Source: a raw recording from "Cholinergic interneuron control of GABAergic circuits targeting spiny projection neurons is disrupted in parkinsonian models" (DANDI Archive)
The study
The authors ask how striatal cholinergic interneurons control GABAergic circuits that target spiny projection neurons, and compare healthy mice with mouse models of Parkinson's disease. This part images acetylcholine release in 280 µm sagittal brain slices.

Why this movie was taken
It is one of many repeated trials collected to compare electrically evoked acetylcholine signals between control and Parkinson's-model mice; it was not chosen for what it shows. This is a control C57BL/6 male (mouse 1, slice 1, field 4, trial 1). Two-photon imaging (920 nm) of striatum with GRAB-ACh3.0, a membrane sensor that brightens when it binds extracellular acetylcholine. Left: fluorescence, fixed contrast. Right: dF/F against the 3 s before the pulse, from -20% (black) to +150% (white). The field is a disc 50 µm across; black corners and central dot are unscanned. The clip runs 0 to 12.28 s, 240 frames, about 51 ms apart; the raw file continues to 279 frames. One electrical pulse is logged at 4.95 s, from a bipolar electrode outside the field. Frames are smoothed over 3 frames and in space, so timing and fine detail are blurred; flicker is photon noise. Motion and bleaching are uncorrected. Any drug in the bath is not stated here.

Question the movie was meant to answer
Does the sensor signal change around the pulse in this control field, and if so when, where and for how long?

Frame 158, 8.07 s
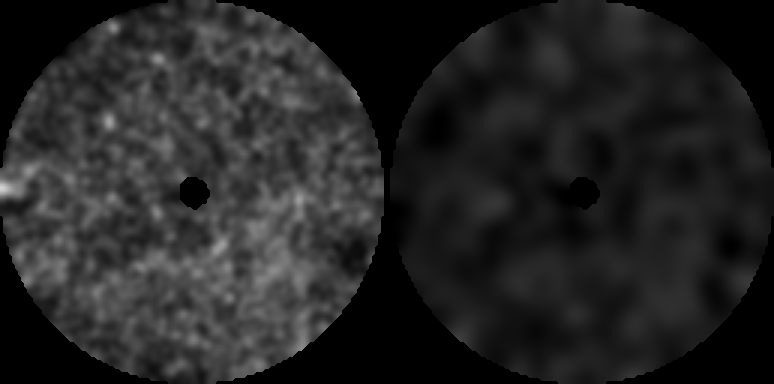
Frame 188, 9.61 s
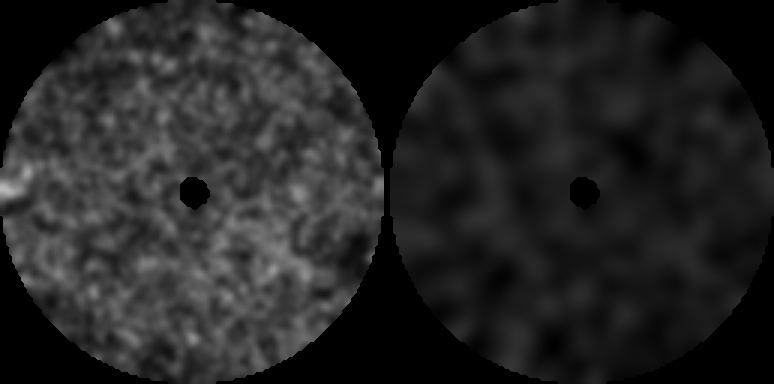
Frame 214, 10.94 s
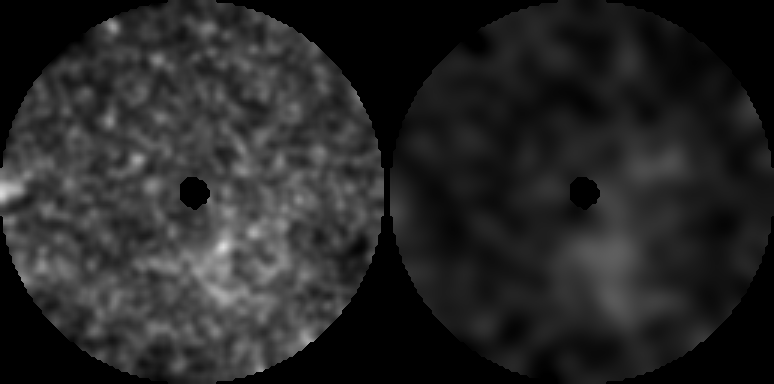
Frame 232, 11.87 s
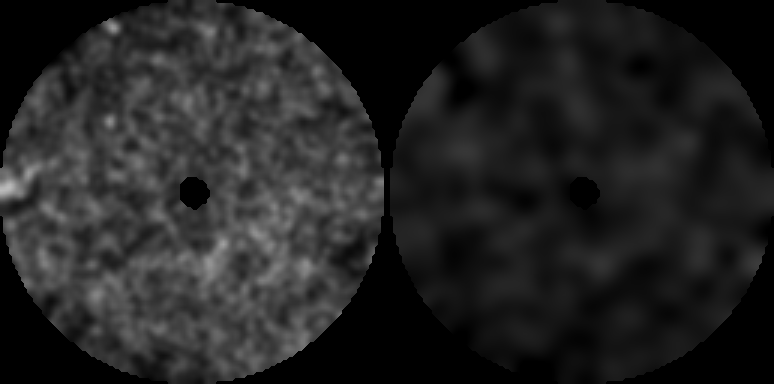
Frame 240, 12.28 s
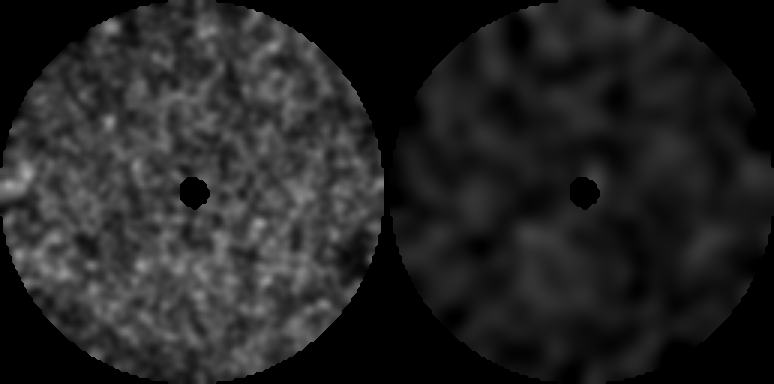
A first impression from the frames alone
Confined acetylcholine-like transient about 6 s after the pulse. Seen: the field is flat at 10.84 s; by 10.94 s one zone reaches 30-40% dF/F, crests near 40-50% at 11.00 s and is nearly gone by 11.41 s. Raw fluorescence brightens in the same place, the peak is more than twice the strongest resting flicker, and landmarks stay put. Inference: spontaneous release from one cholinergic axon or a few, showing that tonic activity can appear as discrete micrometre-scale events rather than only a smooth ambient level. It happened once, no spikes were recorded, and the bath is unknown.

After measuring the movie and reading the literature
A rare local acetylcholine-like flash without a pulse
Once in about 44 seconds of quiet recording across six movies, about six seconds after the only logged electrical pulse, a patch of mouse striatum roughly 10 micrometres wide briefly brightened as it would if acetylcholine had been released there; the cause was not tested.

What could not be tested comes first: there is no tetrodotoxin, dead sensor, second colour, spike recording or unstimulated run, and only one event, in one of six movies. Its cause is therefore inferred.

The brightening itself is real. After the evoked acetylcholine response had returned to baseline, one patch brightened again at about 10.93 s with no logged pulse. Within a 4 µm radius it rose to 0.50 dF/F, almost 16 times the quiet noise, and was nearly gone by 11.4 s, while tissue more than 18 µm away moved by about 0.03 at most. The core measures 7 x 11 µm and decays with a constant of 0.26 s. The first reader's place, time and size are right, except that the footprint is wider, with a weaker second focus some 19 µm away. That focus appears 93 ms later, but the evoked response has an uncertain 42 ms offset between the same places, so a true delay is not established.

Averaging three frames or excerpting the file could not make a local nine-frame decay. The microscope scans in a spiral, so flicker should draw rings, arcs or a full disc, yet sectors at the same radius stayed flat. There was no sideways movement, and distant texture was unchanged. One sign points the other way: the bright body at the left edge rose slightly above its late quiet range.

Local acetylcholine release by one or a few axons is the likeliest cause. Driving one interneuron in a slice is known to give a signal with this sensor, and the peak is 64% of the evoked one in that zone. Against it, the event fades about twice as fast as the evoked response in the same place, and the second focus fades faster than any of 49 evoked patches in this field. Smaller clouds may clear faster, but an autofluorescent or pH flash is not excluded.

The claim that tonic activity shows up as discrete events is not supported: one event was seen in 44 s. At full size 32 of 60 injected copies passed the strict threshold in the other movies, and at half size 4 of 60, so smaller events could be common and unseen.

The source paper averages trials and reports evoked amplitude. The nearest paper opened, PMC10611775, shows driven single-interneuron acetylcholine release and spontaneous local dopamine events. What is left as new is one unprompted acetylcholine-sensor event, an expected kind.

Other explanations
- Photon noise or processing artefact, <1%: 15.8 SD over many frames. The display's 1-2-1 averaging spreads a step by one frame each side and cannot make a 9-frame decay; spatial smoothing was 1.2 raw pixels and cannot make a 7 x 11 µm patch. The left panel has no baseline division.
- Laser, detector or stray-light flicker, <1%: Methods state spiral galvo scanning, so a flicker should give rings, arcs or a whole disc. At radius 5-16 µm the sectors from 150 through 180 to -60 degrees stay at -0.01 to +0.02, while 60-90 degrees gives 0.34.
- Motion or focus shift, about 2%: no lateral shift, distant texture unchanged. The left-edge body's rise to 623 speaks mildly the other way, so a very local axial movement is not excluded.
- Autofluorescent flash, debris or local pH change, about 10%: no second colour or dead sensor. In-place decay argues against drifting debris; the faster fade than the evoked response in the same place leaves this open.
- Delayed or unlogged effect of stimulation, about 12%: an unlogged electrode pulse should light the whole field as the logged one did. A delayed, pulse-triggered discharge in one axon cannot be excluded from one trial.

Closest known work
Nearest: PMC10611775 (opened by keyword), Acetylcholine waves and dopamine release in the striatum. Same: GRAB-ACh3.0 in mouse striatal slice; repeated activation of one interneuron every 5 s reliably released acetylcholine (Supplementary Fig. 2b, not seen). It also reports very local, irregular spontaneous dopamine events, about 1 per minute in two-photon fields, and cites stimulated or spontaneous acetylcholine-mediated EPSPs in dopamine axons (Kramer et al.). Differs: acetylcholine there was driven by patch clamp; the spontaneous local events were of dopamine; its spontaneous acetylcholine waves were in vivo and much larger. Left as new: one unprompted acetylcholine-sensor event imaged at about 10 µm scale in a slice.
- PMC12711930 (opened): two-photon iAChSnFR in behaving mice, differences between 50 x 50 µm tiles. Differs: in vivo, task-locked, each tile as large as this field.
- PMC7925691 (opened): retina, ACh3.0 imaging of release at single varicosities and spontaneous cholinergic currents. Differs: tissue and scale.
- PMC8878708 (opened): review and model of striatal acetylcholine spread; no imaged event.
- PMC11976267 (opened): nothing comparable in the passages read.
I found no printed image of an unprompted local acetylcholine transient in a striatal slice; the search covered open-access titles and abstracts only.

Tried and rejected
- A real delay between the two foci: not established, because the evoked response shows an uncertain 42 ms offset (-10 to 67) between the same places.
- Decay match as proof of the sensor: not upheld locally; the event is faster than the evoked response in both foci.
- Fine-texture match as proof of sensor signal: quiet blocks give nearly the same correlation.
- Coarse match of event map to evoked map: 0.006.
- A weak bump at frames 164-168 in the same zone as a smaller repeat: about 2 SD, not counted; the zone's quiet maximum, 0.085, is at frame 168.
- High local values in other movies (for example 0.41 in rec_16207810): a comparable value, 0.34, occurs before the pulse at the same pixel, and none passes a local-noise, multi-frame test.
- An apparent drop in distant texture during the event: vanished with a held-out reference.
- First event-injection run returned no output; repeated in lighter form.

